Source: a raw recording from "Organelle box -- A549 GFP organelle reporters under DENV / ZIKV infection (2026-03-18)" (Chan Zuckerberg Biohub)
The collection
Live A549 human lung adenocarcinoma cells, each well carrying one GFP-tagged organelle marker, were imaged in 3D every 6 h in two uninfected wells, one Dengue-infected well and one Zika-infected well. For the MAP4 marker there are 18 uninfected, 9 Dengue and 9 Zika fields.

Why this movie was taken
It is one uninfected control field, from well A1, for comparison with infected fields shown with the same layout and fixed contrast. Nobody chose it for what it shows, and it may be uneventful. Left: GFP-tagged MAP4, a microtubule marker, as a maximum projection that may not span the cells' full depth; it is reduced in size, shown with gamma 0.7, and its brightest parts can saturate. Right: label-free phase of the same field, one plane, reconstructed from brightfield. Spinning-disk confocal; 0.353 µm per pixel. There are only four frames, at 0, 6, 12 and 18 h after the first, so cells can move, divide or detach unseen between them. Bleaching, drift and focus are not corrected. Nuclei and membranes have no channel here. Fields of one well may overlap and are not independent replicates.

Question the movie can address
What do the MAP4 signal, cell shape and cell number do over 18 h without infection?

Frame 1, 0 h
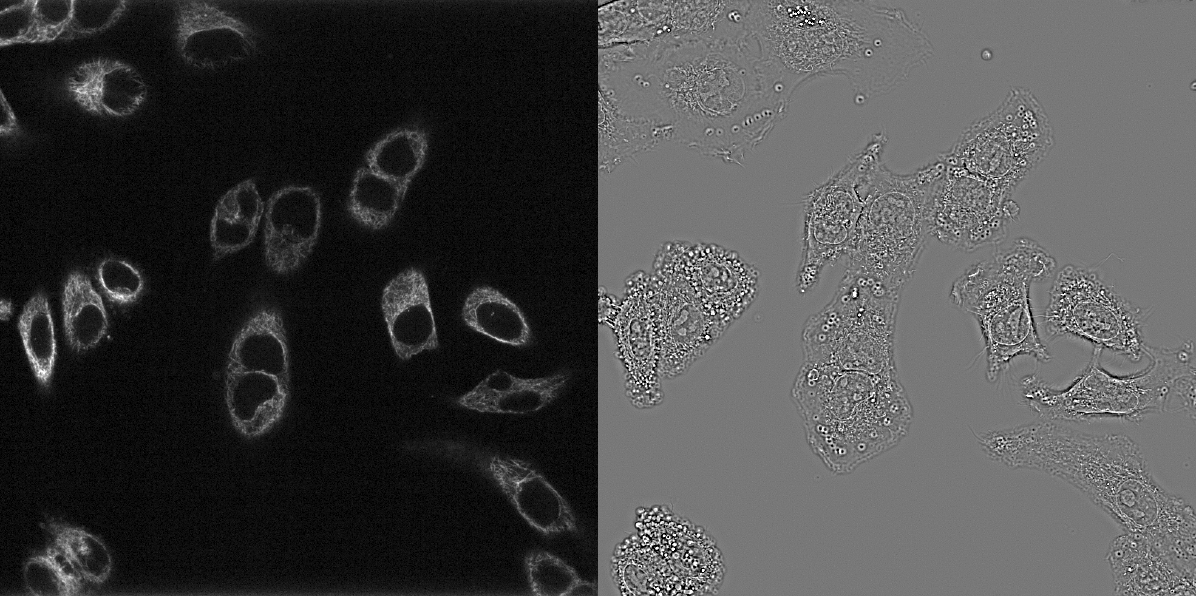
These A549 cells, a lung adenocarcinoma line, build a microtubule network that supports their shape, carries vesicles and organelles, and is rebuilt into a spindle at each division. MAP4 binds along the microtubule lattice and stabilises it, so GFP-MAP4 reports where microtubules are and how much tagged MAP4 coats them. Zika and other flaviviruses can gather microtubules near the nucleus or into cages around their replication sites in some cell lines, though not in all (PMC10766649); this uninfected field shows what the network does without a virus.

The cells are in interphase as far as the frame shows: MAP4 forms fine filaments around nuclei that exclude it, and no spindle or rounded mitotic cell is evident. The network is often polarised, with a dense fan of filaments on one side of the nucleus in the upper-left cell, probably near its centrosome. Phase shows cells spread well beyond their MAP4 arrays, which with their nuclei fill only about a third of the cell-covered area, so thin margins either hold few labelled microtubules or lie partly outside the projected depth. MAP4 therefore makes the cells look more solitary than they are: the upper central cells, the pair to their right and the pair below already touch through these margins. About half the field is still bare, leaving room to migrate and divide. Several cells, notably in the left and lower-left groups, are packed with refractile granules, possibly lipid droplets or other vesicles; granularity therefore already varies without infection.

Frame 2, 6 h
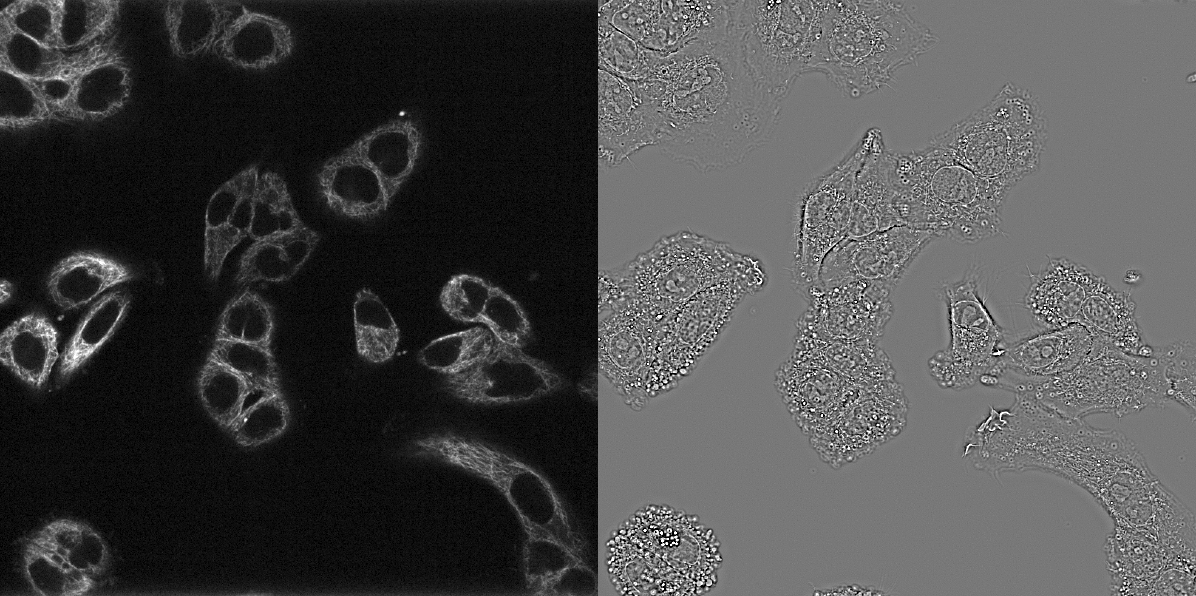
The population is growing: cells have probably entered mitosis, divided and rebuilt interphase arrays between frames. Two cases are clearest. In the lower central pair, two nuclear voids have become four in a chain within almost the same phase footprint, as expected if both cells divided in place and the daughters stayed attached. On the right, the granular cell that had one nucleus now shows two, side by side within a single granular outline, so its daughters probably shared out its vesicles as well as its microtubules. The pair above the chain now looks like at least three cells. At the top, two nuclei about 22 µm apart, each ringed by MAP4, lie where one was visible at the field edge, and one more cell on the right could be a daughter or an arrival. No spindle was caught, which fits mitosis being short (about an hour in many cultured lines) beside 6 h sampling.

The interphase networks also reorganise as cells move. The three left-hand cells have shifted, and MAP4 gathers into dense curved bundles along their nuclei while phase shows the group spreading flatter. In the lower-right cell, long, roughly parallel filaments now appear in an extension that phase already showed at 0 h, where MAP4 was only a blur; they probably support its polarity, but the projected depth may simply capture them better now. Divided, notched voids elsewhere may be lobed nuclei, so void counts alone do not prove division. The lower-left group remains heavily granular.

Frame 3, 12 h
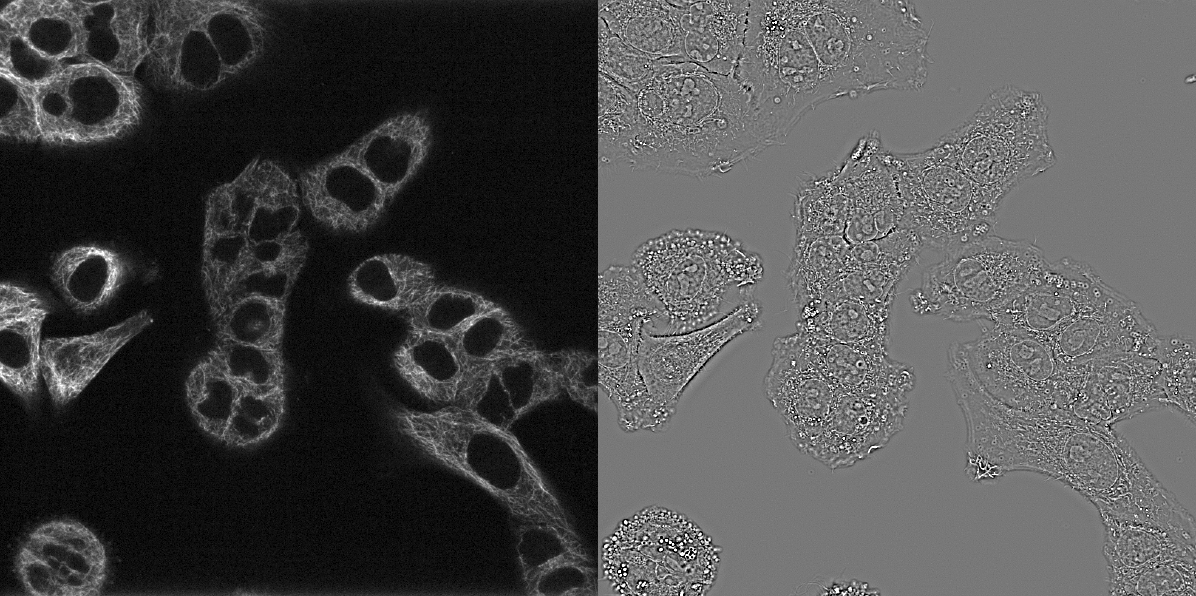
The cells are now mainly joining and spreading rather than clearly multiplying. The cell that stood apart beside the right-hand group has probably migrated into it, since about five nuclear voids remain there, as many as the group and that cell had together at 6 h. Its thin margin also reaches the upper-right pair, so the central and right-hand islands, separate in phase at 6 h, now touch. A549 cells are epithelial, so new cell-cell adhesions may hold these contacts, though nothing here labels junctions. In the central column the cells were already in contact; what changes is that MAP4 arrays now extend up to the shared borders, through spreading or a better captured depth. The chain's four voids persist, which fits four established interphase cells, while the group above may have gained one cell.

Microtubule arrays follow shape. The narrow left-hand cell has flattened into a triangle, its MAP4 bundles opening into a mesh across the nuclear region and along a pointed protrusion. Its upper neighbour instead holds a tight perinuclear ring, though phase shows its body reaching farther. The two nuclei at the top now lie against each other inside what looks like one MAP4 array, either two closely packed cells or one binucleate cell. In the central column, faint MAP4 within one rounded void is probably microtubules passing over the nucleus or in a nuclear fold; no spindle is visible. The lower-left group stays rounded and granular.

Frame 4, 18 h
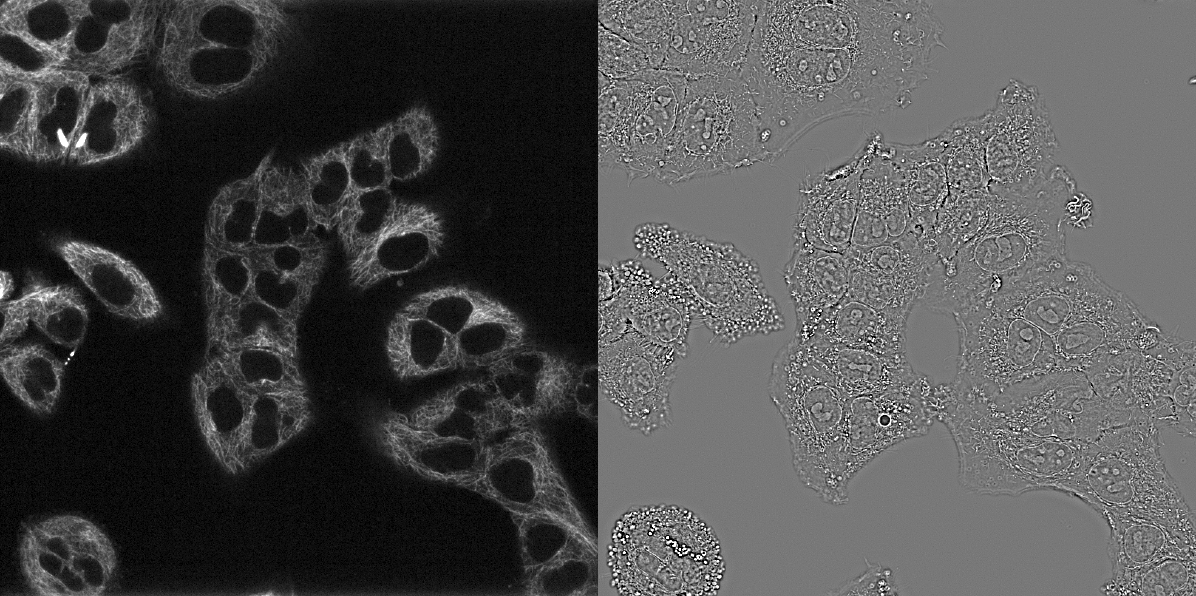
Division has now probably been caught at its last step. In the upper-left island, a large cell that held one big nucleus and a smaller nuclear compartment at 12 h is replaced by two cells with lobed nuclei. Two saturated MAP4 rods, each about 6 to 7 µm long, face each other across the new border. They are probably the two halves of a midbody bridge, the packed spindle remnant that links sisters until abscission, although their tilted arrangement leaves an unusual MAP4 bundle possible. The sisters already have interphase arrays, so they would be late in cytokinesis. In the left-hand group, bright beads between two cells may be a thinner, stretched bridge, perhaps from the triangular cell, or MAP4 left in a retraction fibre.

Other growth is inferred. The upper-right pair is now about five cells, best explained by both cells dividing and the cell above the right-hand group moving up beside them; phase shows its thin margin still meeting the right-hand group, though their MAP4 arrays have separated. The large polarised lower-right cell has probably divided too. On the right, three nuclei have drawn together inside a shared ring of MAP4, and at the top two remain pressed together, so some cells may hold more than one nucleus.

The central and right-hand islands, linked above since 12 h, now also meet below and enclose a cell-free gap. The ring-shaped cell has elongated, its microtubules aligning with its long axis. The lower-left group remains granular, so over 18 h uninfected cells multiply, merge and keep filamentous networks.

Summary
A549 cells maintain a microtubule network that holds their shape and is dismantled and rebuilt at each division; GFP-MAP4 reports where it coats that network. At 0 h interphase arrays surround dark nuclei and look scattered, but phase shows that the central cells and the upper-right pair already touch through thin margins. By 6 h the lower central chain shows four nuclear voids instead of two, and a granular cell on the right has become a pair, probably through unseen mitoses, while the left-hand cells move and bundle their microtubules. By 12 h a cell beside the right-hand group has joined it and touched the upper-right pair, linking the central and right-hand islands, and a narrow left-hand cell has spread into a triangle. At 18 h two saturated MAP4 rods across a new border in the upper-left island probably mark a midbody bridge, and a beaded strand in the left group may be another. The upper-right pair has become about five cells, and a second contact between the central and right-hand islands encloses a gap. Between divisions, then, arrays re-form and follow each cell's changing shape, while growth and migration turn neighbouring groups into larger islands.

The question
Partly answered. MAP4 stays filamentous in all four frames, without field-wide collapse. MAP4 arrays with their nuclei fill about a third of the cell-covered area at 0 h and about 60% at 18 h. Three other control fields and one Dengue field show a similar rise, so it is not a sign of infection; cell spreading and a shift in the captured depth could both contribute. Intensity also changes unevenly between cells, and bleaching and focus prevent reading that as expression. Cells spread, elongate and join, covering about 48% of the field at 0 h and 64% at 18 h; the lower-left group stays rounded. Cell number rises: I estimate low twenties of cells at 0 h, about 30 at 6 h, low thirties at 12 h and high thirties at 18 h, but lobed nuclei, overlap and edge crossings make this rough. The probable midbody at 18 h supports division; other gains are inferred across 6 h gaps. Cell loss cannot be excluded, and one field cannot represent the uninfected population.

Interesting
1. Many nuclei look lobed at 18 h, including those beside the paired rods. The top large cell may contain two nuclei: they lay about 22 µm apart, each ringed by MAP4, at 6 h and were pressed together in one array from 12 h. This could reflect the abnormal chromosome number of A549, which is hypotriploid (PMC8269359), failed or reversed cytokinesis, or nuclear indentation by MAP4-stabilised microtubules. Lobing: moderately sure; binucleation: unsure. Image DNA and membrane markers every few minutes, comparing tagged and untagged cells.

2. The lower-left group stays rounded and granular at all four times, and its MAP4 signal surrounds several dark compartments. It could be stressed, lipid-loaded or vacuolated, or multinucleate; A549 cells kept long in culture can build lipid-rich multilamellar bodies (PMC5085087), though nothing shows that here. Its persistence is clear; its cause is not. Lipid, lysosome, DNA and viability dyes would separate these, and would matter before granularity is used to score infection.

3. The central and right-hand islands meet at two places, at 12 h and at 18 h, and so surround a cell-free gap. This may be adhesion-driven assembly of an epithelial sheet, or simply crowding; the contact is visible, the mechanism is a guess. Label E-cadherin, track cells more often, and test whether blocking adhesion or proliferation prevents joining.

